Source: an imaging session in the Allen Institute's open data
# A motor cortex neuron that fired longer, but no harder

For twenty minutes, one neuron in a mouse's motor cortex controlled the approach of a water spout. In that time the experimenter nearly tripled the amount of activity that a drop of water cost. In other mice, neurons given this role usually grow more active. This one did not. Its bursts opened at the same average height at the end as at the start, and the same height as when the mouse sat with nothing to do.

What differed was how long a burst lasted. At rest, most bursts died away in about a second, and so did most responses to the tone that began each trial. Bursts that arose in mid-trial tended to carry on until the spout arrived, and then they stopped. Nearly the same neighbours took part at rest and in the task. The mouse seems to have worked the spout with a pattern that its cortex already produced, by keeping it going.

## The circuit and the task

Layer 2/3 of motor cortex receives signals from sensory cortex, frontal cortex and thalamus. Its neurons excite one another, recruit local inhibition, and drive the deeper cells that send commands out of the cortex. A brain-computer interface makes one of these neurons, the conditioned neuron, the sole route to reward. The animal can use any means it has to drive that cell.

Here a three-month-old, water-restricted male mouse sat head-fixed while calcium signals were imaged 150 micrometres deep in primary motor cortex, 58 times a second. The experimenter outlined 29 cells. Two pairs of outlines appeared to overlap partly, so 27 cells are counted. The mouse carried a Cas9 transgene, but the records name no gene edit, no cell type and no history of training.

About 100 seconds of rest preceded 127 trials. Each trial began with a tone, and at once the spout began to advance at a speed set by the conditioned neuron's brightness. If it covered 7 mm within 10 seconds, the next lick released water. About three seconds later it withdrew, although after a success it first waited for the neuron to be briefly quiet. The neuron's trace alone reproduced the outcome of every trial, and the time of success to a median of 0.13 seconds, which confirms both the cell's identity and the timing.

Activity below means fluorescence as a percentage above a cell's own baseline, and changes are in percentage points. A burst means a sudden rise from quiet, since single spikes were not resolved. All measurements come from this one session unless credited to other work.

## The price rose and the neuron did not follow

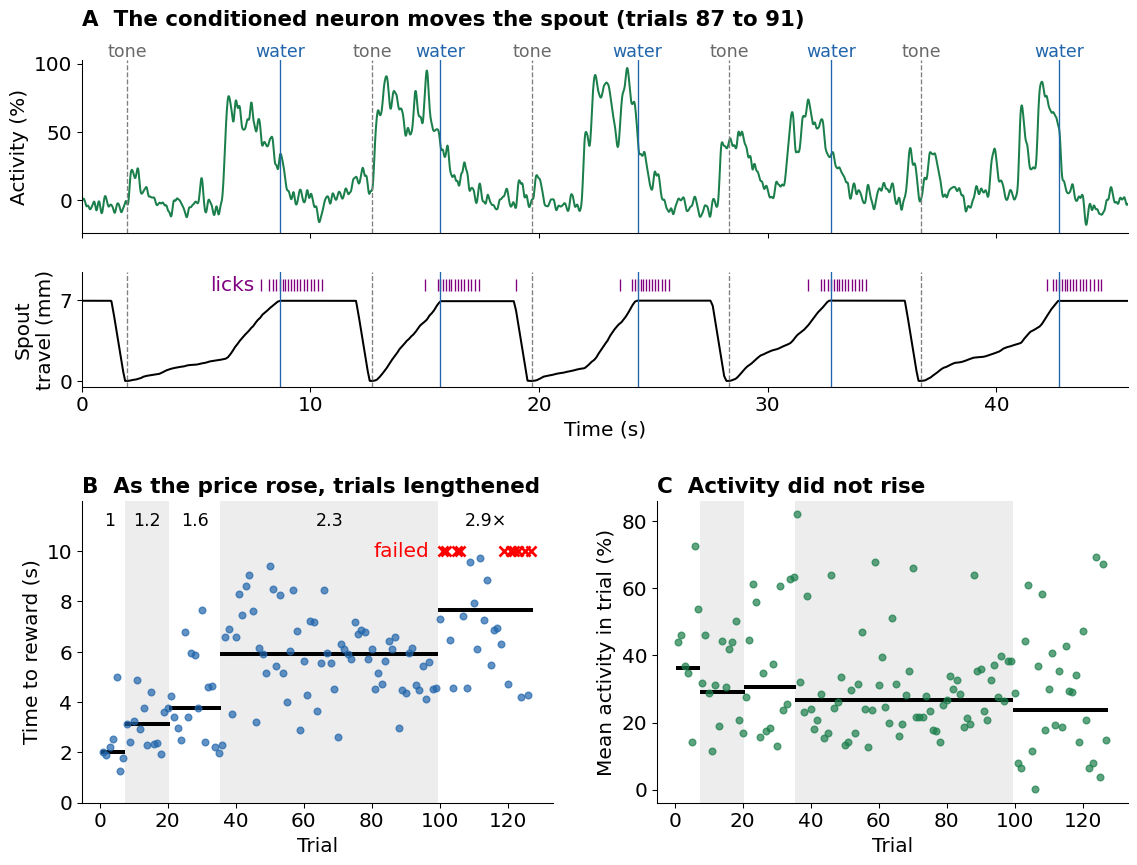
The price of water, meaning the summed signal needed to bring the spout in, rose in four steps to 2.9 times its starting value. The conditioned neuron's mean activity during trials was 31% over the first 35 trials, 27% over the next 64 and 24% over the last 28. Raw brightness did not rise either. The mouse paid in time: the median trial lengthened from 2.0 to 7.7 seconds (black bars in B, with failures counted as 10 seconds). It won the first 100 trials and then failed 10 of the last 27.

That long winning run overstates the mouse's skill. The spout crept forward even when the neuron was quiet, just fast enough at the starting price to arrive unaided, and fast enough at the final price to cover 40% of the way. The neuron's resting activity would have won about 70 to 100 trials, depending on the allowance made for its dimmer baseline at rest. Its task activity, shifted to random times, would have won about 110, against the real 117. Its timing did buy speed. Real trials averaged 5.6 seconds against 6.8 for shifted activity, and none of 1,000 shifts did as well.

One stretch may show learning. During 64 trials at a fixed price, the median trial shortened from 6.7 seconds in the first quarter to 5.1 in the last. But the neuron's baseline also brightened by about 5%, which by itself speeds the spout. With that drift allowed for, the improvement is smaller and no longer reliable, so it remains unproven.

In other mice on a closely related task, conditioned neurons roughly doubled their activity within 40 trials (Daie and colleagues, 2026, preprint). Those neurons were chosen for responding weakly at the start of a trial. This one responded strongly from the outset. One guess at the reason for its flat course is that a cell which already wins every trial gives the circuit little reason to change. Failures began only in the last five minutes.

## After the tone, the neuron either held or stalled

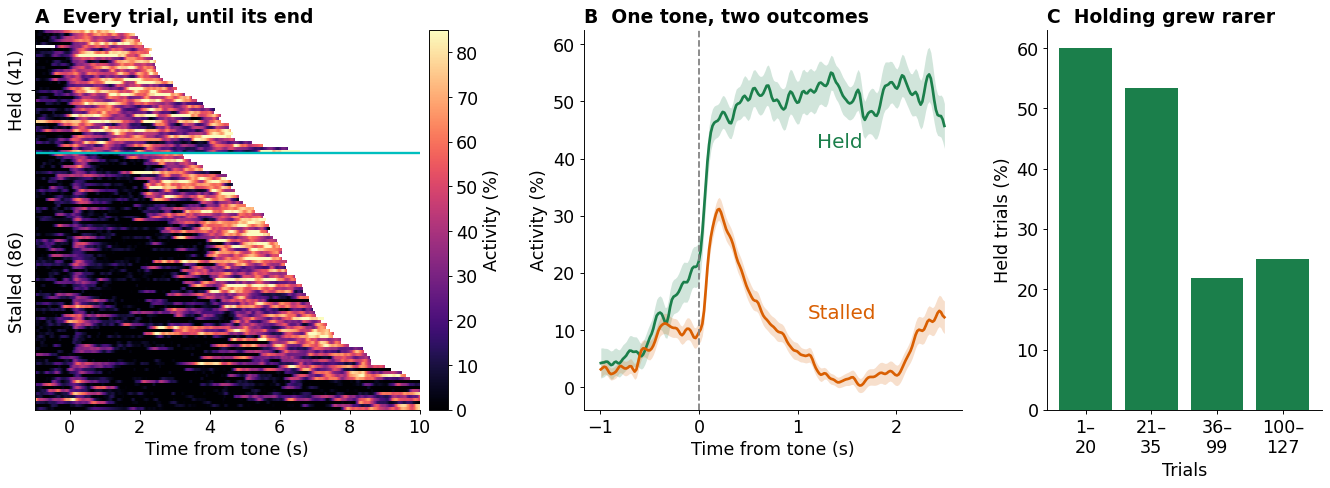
The tone, with the start of the spout's advance, lifted the conditioned neuron on 87% of trials, by 20 points on average, with half the rise complete in about 80 milliseconds. What followed was close to all or none. On 41 trials the neuron held its activity, at a median of 46% between 0.9 and 1.8 seconds after the tone. On the other 86 it stalled, falling back to 3%. The dividing line was 25%, and only 13 trials lay within ten points of it.

After a stall, the neuron started afresh a median of 3.6 seconds after the tone, with no new cue. That wait shortened from about four seconds to about three across the fixed-price stretch, a modest hint of learning that does not depend on baseline brightness. At the final price it lengthened to five seconds or more.

Stalling was costly, as the rule of the task ensures. At one fixed price, held trials took 3.8 seconds and stalled trials took 6.1. All ten failures began with a stall. Reinforcement should therefore have favoured holding, yet holding became rarer. The neuron held on 57% of the first 35 trials and on 23% of the remaining 92. Its immediate response to the tone barely changed, from 22 points to 19. The signal still arrived, but it less often set off anything lasting.

Eight neighbours that rise during the spout's approach split the same way, averaging 12% on held trials and 3% on stalled ones. The outcome may have been partly settled in advance. Just before the tone, the conditioned neuron stood at 18% on trials it would hold and 10% on trials it would not, a difference at the edge of significance.

A plausible mechanism has two parts: a fast, dependable input at the start of the trial, and a separate sustaining drive that engages only sometimes. Why that drive followed the tone less often is a guess. The mouse may have grown less thirsty, or a slower spout may have made an immediate effort seem less worthwhile. Price and elapsed time rose together, so this session cannot separate the two.

## Mid-trial bursts outlasted those at rest

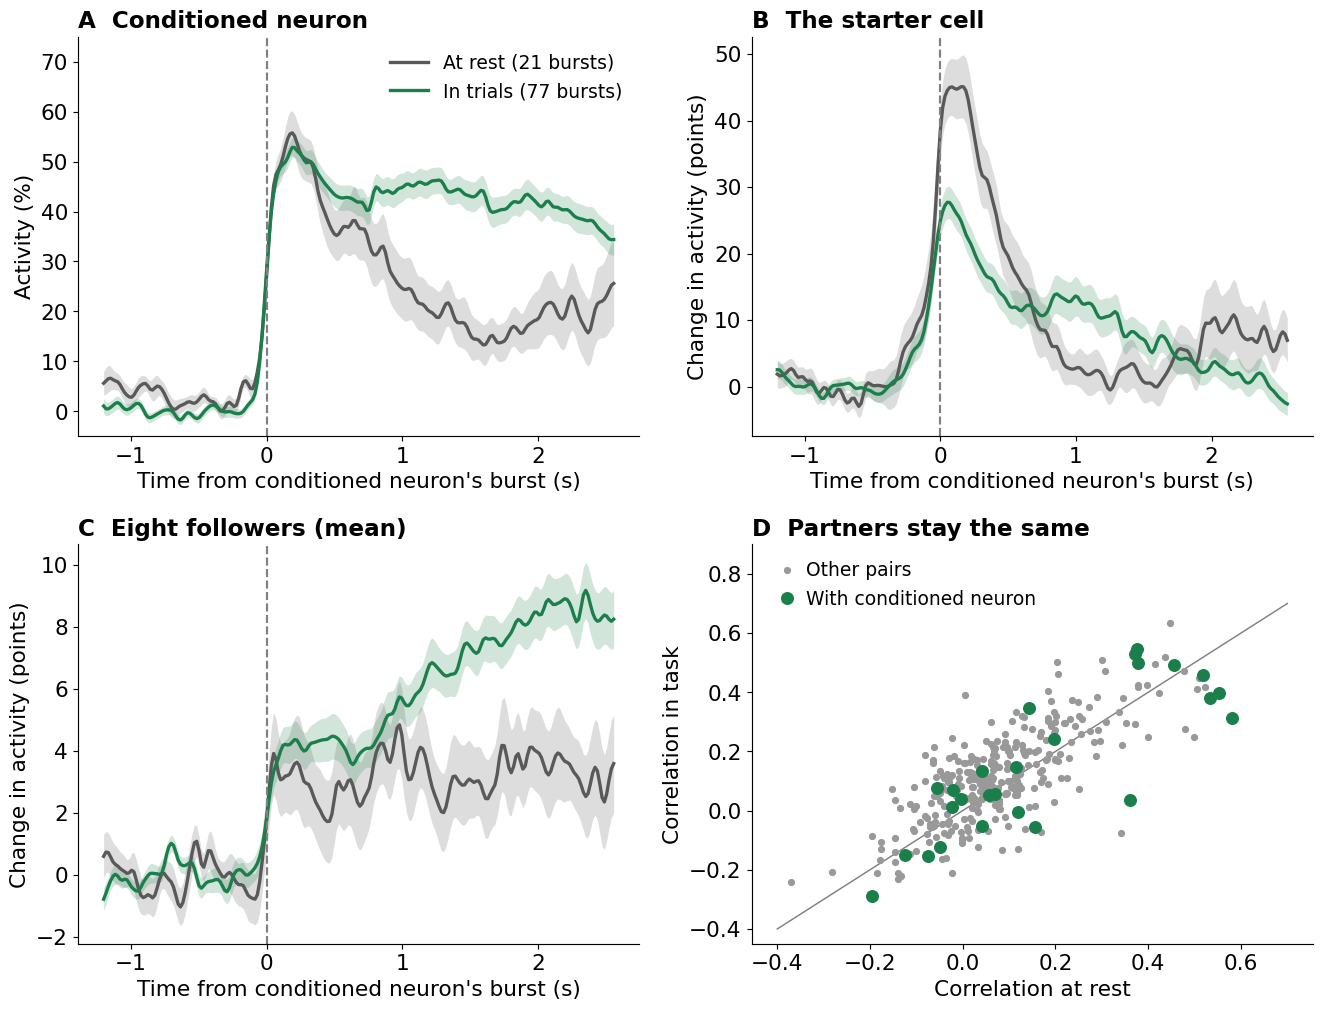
Bursts that began in mid-trial, well after the tone, can be compared with bursts at rest. Single bursts opened anywhere from about 30% to 75%, but the average openings were almost identical (A; shading shows standard errors). Over the first third of a second, 77 mid-trial bursts averaged 50% and 21 bursts at rest averaged 52%. Then they parted. One to two seconds after onset, the neuron was still at 44% in trials but had fallen to 18% at rest. The median burst stayed above 20% for 2.4 seconds in trials and 0.9 seconds at rest, even though reward cut many trial bursts short.

Being in a trial was not enough to prolong a burst. Those that the tone set off from quiet had fallen to 20% over the same interval, much like those at rest. Nor were long bursts new. About one resting burst in six lasted more than two seconds, against at least half of those in mid-trial.

The prolonged activity was uneven. Unbroken stretches above 30% or 40% were not reliably longer than at rest. The neuron seems to have been driven again and again before it could fall quiet. Licks on the spout were not required, since the 43 bursts with no such lick in their first two seconds still stood at 39%.

The strength of these bursts did not build up over the session. Across four successive stages, they opened at 48%, 51%, 49% and 53%, and their later levels were 40%, 47%, 44% and 41%. The neuron met a higher price by going on for longer: its last run of activity before water grew from about two seconds in the first 35 trials to about four at the final price.

The mouse may have brought this persistence from earlier days. Alternatively, a thirsty animal expecting water may simply sustain whatever it starts, and rest was recorded only before any water was offered. In either case the likeliest mechanism is continued input to the neuron. A general increase in its excitability should have raised the opening of the burst as well.

## The same cells kept it company at rest

The conditioned neuron rarely acted alone. One neighbour, called the starter cell here for its timing, rose with 20 of the 21 resting bursts and with 90% of the mid-trial bursts (B). It reached half its rise earlier than the conditioned neuron, by about 55 milliseconds at rest and 70 in trials. It also gave the largest response to the tone of any cell, 25 points. It lost half its rise within about half a second, however, even when the conditioned neuron carried on.

The starter cell's part was not fixed. It peaked at about 45 points with resting bursts but only 27 with mid-trial bursts. Its mid-trial response more than doubled over the session, while its baseline brightened by about a quarter, so a change of focus may have contributed.

The eight neighbours that shared in holding and stalling behaved as followers (C). They stepped up with the burst in both settings, and in trials they kept climbing for two seconds. They were picked for their activity in the task, which flatters that contrast, and some of their small signals may come from surrounding axons and dendrites.

Across all 351 pairs of cells, coupling at rest closely predicted coupling in the task (D; correlation 0.76, or 0.65 without the signal common to the whole field). Shuffled cell identities never exceeded 0.33. Nine cells correlated with the conditioned neuron above 0.3 at rest, and eight of them still did in the task. Relationships measured in those 100 seconds of rest predicted the neuron's activity during the task from its neighbours with a correlation of 0.78. Relationships measured in the task itself did only slightly better, at 0.82.

One partner dropped out. Its correlation with the conditioned neuron fell from 0.36 to 0.04, and its large events fell from 12 a minute to under 4. It also dimmed slightly, so focus may matter here too.

Monkeys learn an interface readily when it asks for patterns that their motor cortex already produces (Sadtler and colleagues, 2014). This group of cells fits that picture. Its members probably share an input or excite one another, although the starter cell's lead does not prove a synapse. A plausible guess is that they accompany a movement which the mouse makes briefly at rest and keeps up during trials. Limb and whisker movements were not available to test this.

## Success switched the neuron off

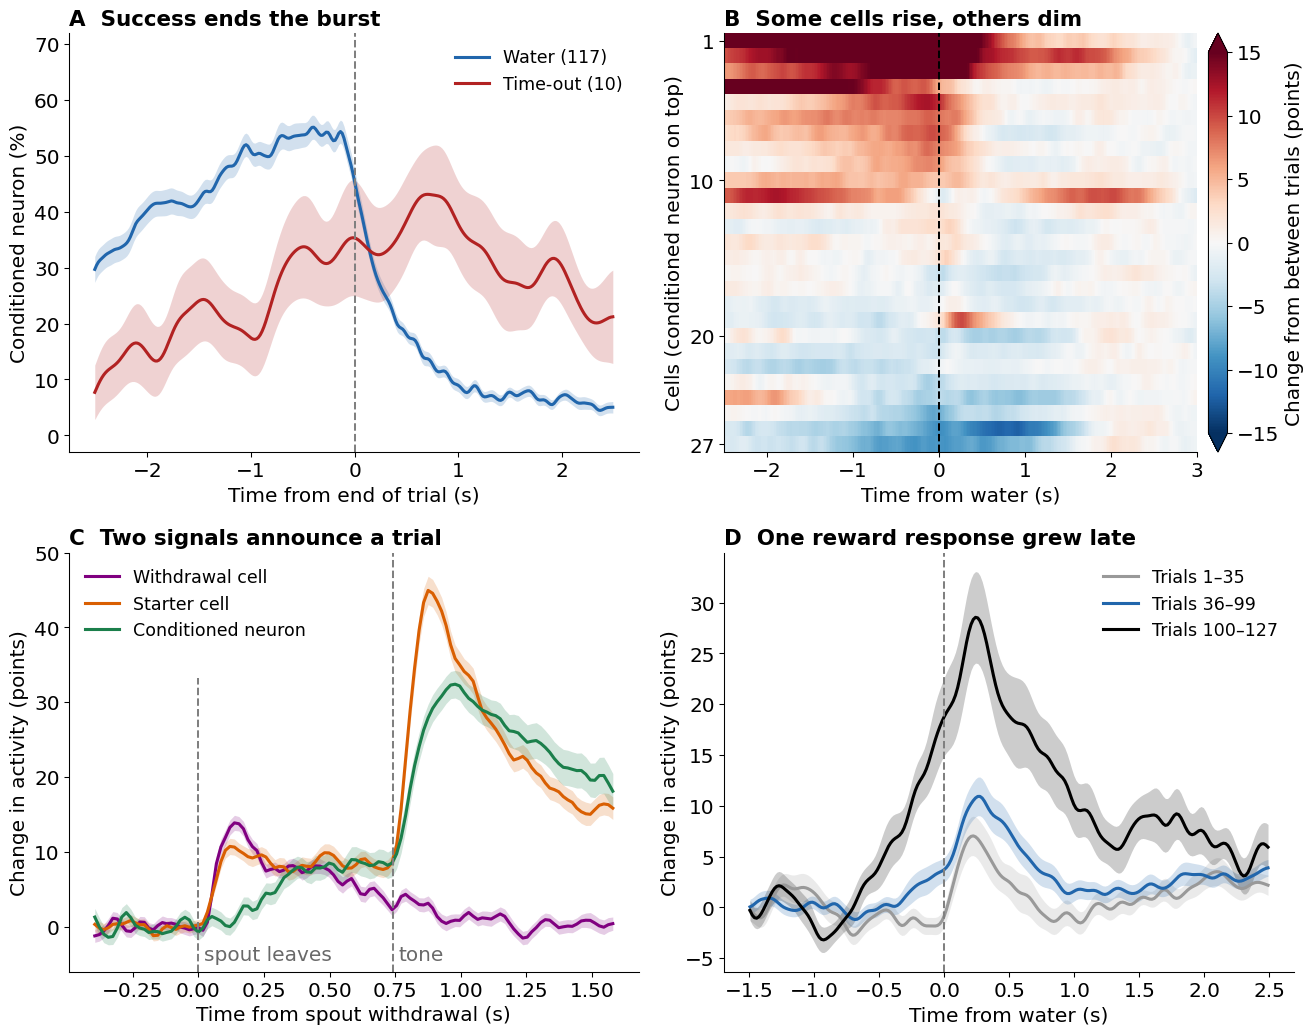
The conditioned neuron fell from 54% just before water to 9% about a second after it (A). It fell on 115 of 117 rewarded trials, and half the fall was over within 0.2 seconds of the water. Some decline is guaranteed, because the spout tends to arrive when the neuron is near a peak. But comparison moments with equally high activity were followed by a fall only to 28%.

Time-outs brought no such fall. The spout stopped, no water came, and the neuron went from 32% to 36%. There were only ten of these trials, all late, and only four found the neuron as active as it usually was at reward. Still, they suggest that it did not need a moving spout to stay active. Nor did licking as such silence it. On 35 trials the tongue reached the dry spout more than 0.8 seconds early. The neuron stayed at 44% through that licking and dropped to 7% only once the trial was won.

At least 14 of the 27 cells fell at this moment, ten of them by more than four points. The simplest reading is that success withdraws the sustaining drive as the mouse turns from working to drinking. Local inhibition could help, since inhibitory neurons in mouse motor cortex are known to respond to reward (Lee and colleagues, 2022). The conditioned neuron's fall had just begun when the water came, about 70 milliseconds after the spout's arrival. Arrival or the expectation of water may therefore start it, although the events were too close to separate.

## Other cells dimmed, or marked the spout's departure

In the last second of the approach, 11 cells were significantly brighter than between trials and about 10 were dimmer, most of those only slightly (B). Alternate trials gave almost the same pattern. During drinking, 12 cells were dimmer, although only four fell by more than four points. The clearest lost 11 points, dimmed on 97% of rewarded trials, and reached its low 0.9 seconds after the water. Its recovery was unrelated to how long the mouse kept licking. Such a cell presumably fires steadily between trials and is inhibited, or loses its input, around reward.

Brain motion, measured about once a second, explained 3% of the conditioned neuron's variance and at most 17% of any cell's. Allowing for it left the large rises and falls nearly unchanged. The many dips of two or three points are less secure, because background fluorescence, blood flow or faster motion could produce them. During drinking, the conditioned neuron's own signal rippled by about seven points in time with the tongue. Seven cells never changed by more than about three points on average.

The circuit also registered the next trial before the tone (C). The spout withdrew about 0.75 seconds ahead of it, and eight cells rose. One responded to 87% of withdrawals, peaking at 13 points with half the rise in about 70 milliseconds. It did not rise to the tone at all. The starter cell answered both events. Such speed suggests sensory input, perhaps motor noise or whisker contact. The contrast between the two cells argues against a single arousal signal reaching every neuron alike.

## A reward response grew, and activity between trials faded

One of the 27 cells rose clearly at reward, and its response grew (D). It averaged 3 points over the first 35 trials, 7 over the next 64 and 21 on the last 18 rewarded trials. By then it was starting about half a second before the water. An outline that partly overlapped it, probably a second cell, rose by 9 points from the outset and by 18 at the end.

The first cell's baseline moved only about 5%, licking in the first second of drinking was unchanged, and it gave no clear response to time-outs. It is tempting to say that the cell signalled rewards that had become uncertain. Against that, the growth began around trial 92, before the first failure. It did not track the wait on individual trials, and the cell also grew more active away from reward.

Two other cells went the opposite way. Over the first 20 trials both were active just before the spout withdrew, at 20%. After trial 35 they managed only 5% and 6% there. Holding declined in roughly the same part of the session, but neither cell predicted whether a given trial would be held. A change in behaviour is the simpler explanation. The mouse was still licking at that moment on about half of the first 20 trials, but on only 9% after trial 35. Early on, one of the cells stood at 23% when licking lingered and 9% when it did not. All these cells were noticed after the fact, and a gradual change in the animal's state could explain any of them.

## What the session suggests

Starting, sustaining and stopping came apart in this small piece of cortex. The start of a burst was quick, and it involved nearly the same cells with or without a task. Stopping was tied closely to success. Sustaining was what set mid-trial bursts apart from resting ones and fast trials from slow ones, and it followed the tone less often as the session wore on.

One mouse and 27 hand-picked cells cannot show how common this arrangement is, or whether the sustaining drive is local or comes from elsewhere in the brain. They do show that an animal can win 92% of its trials through a single neuron without that neuron growing any more active over the session.

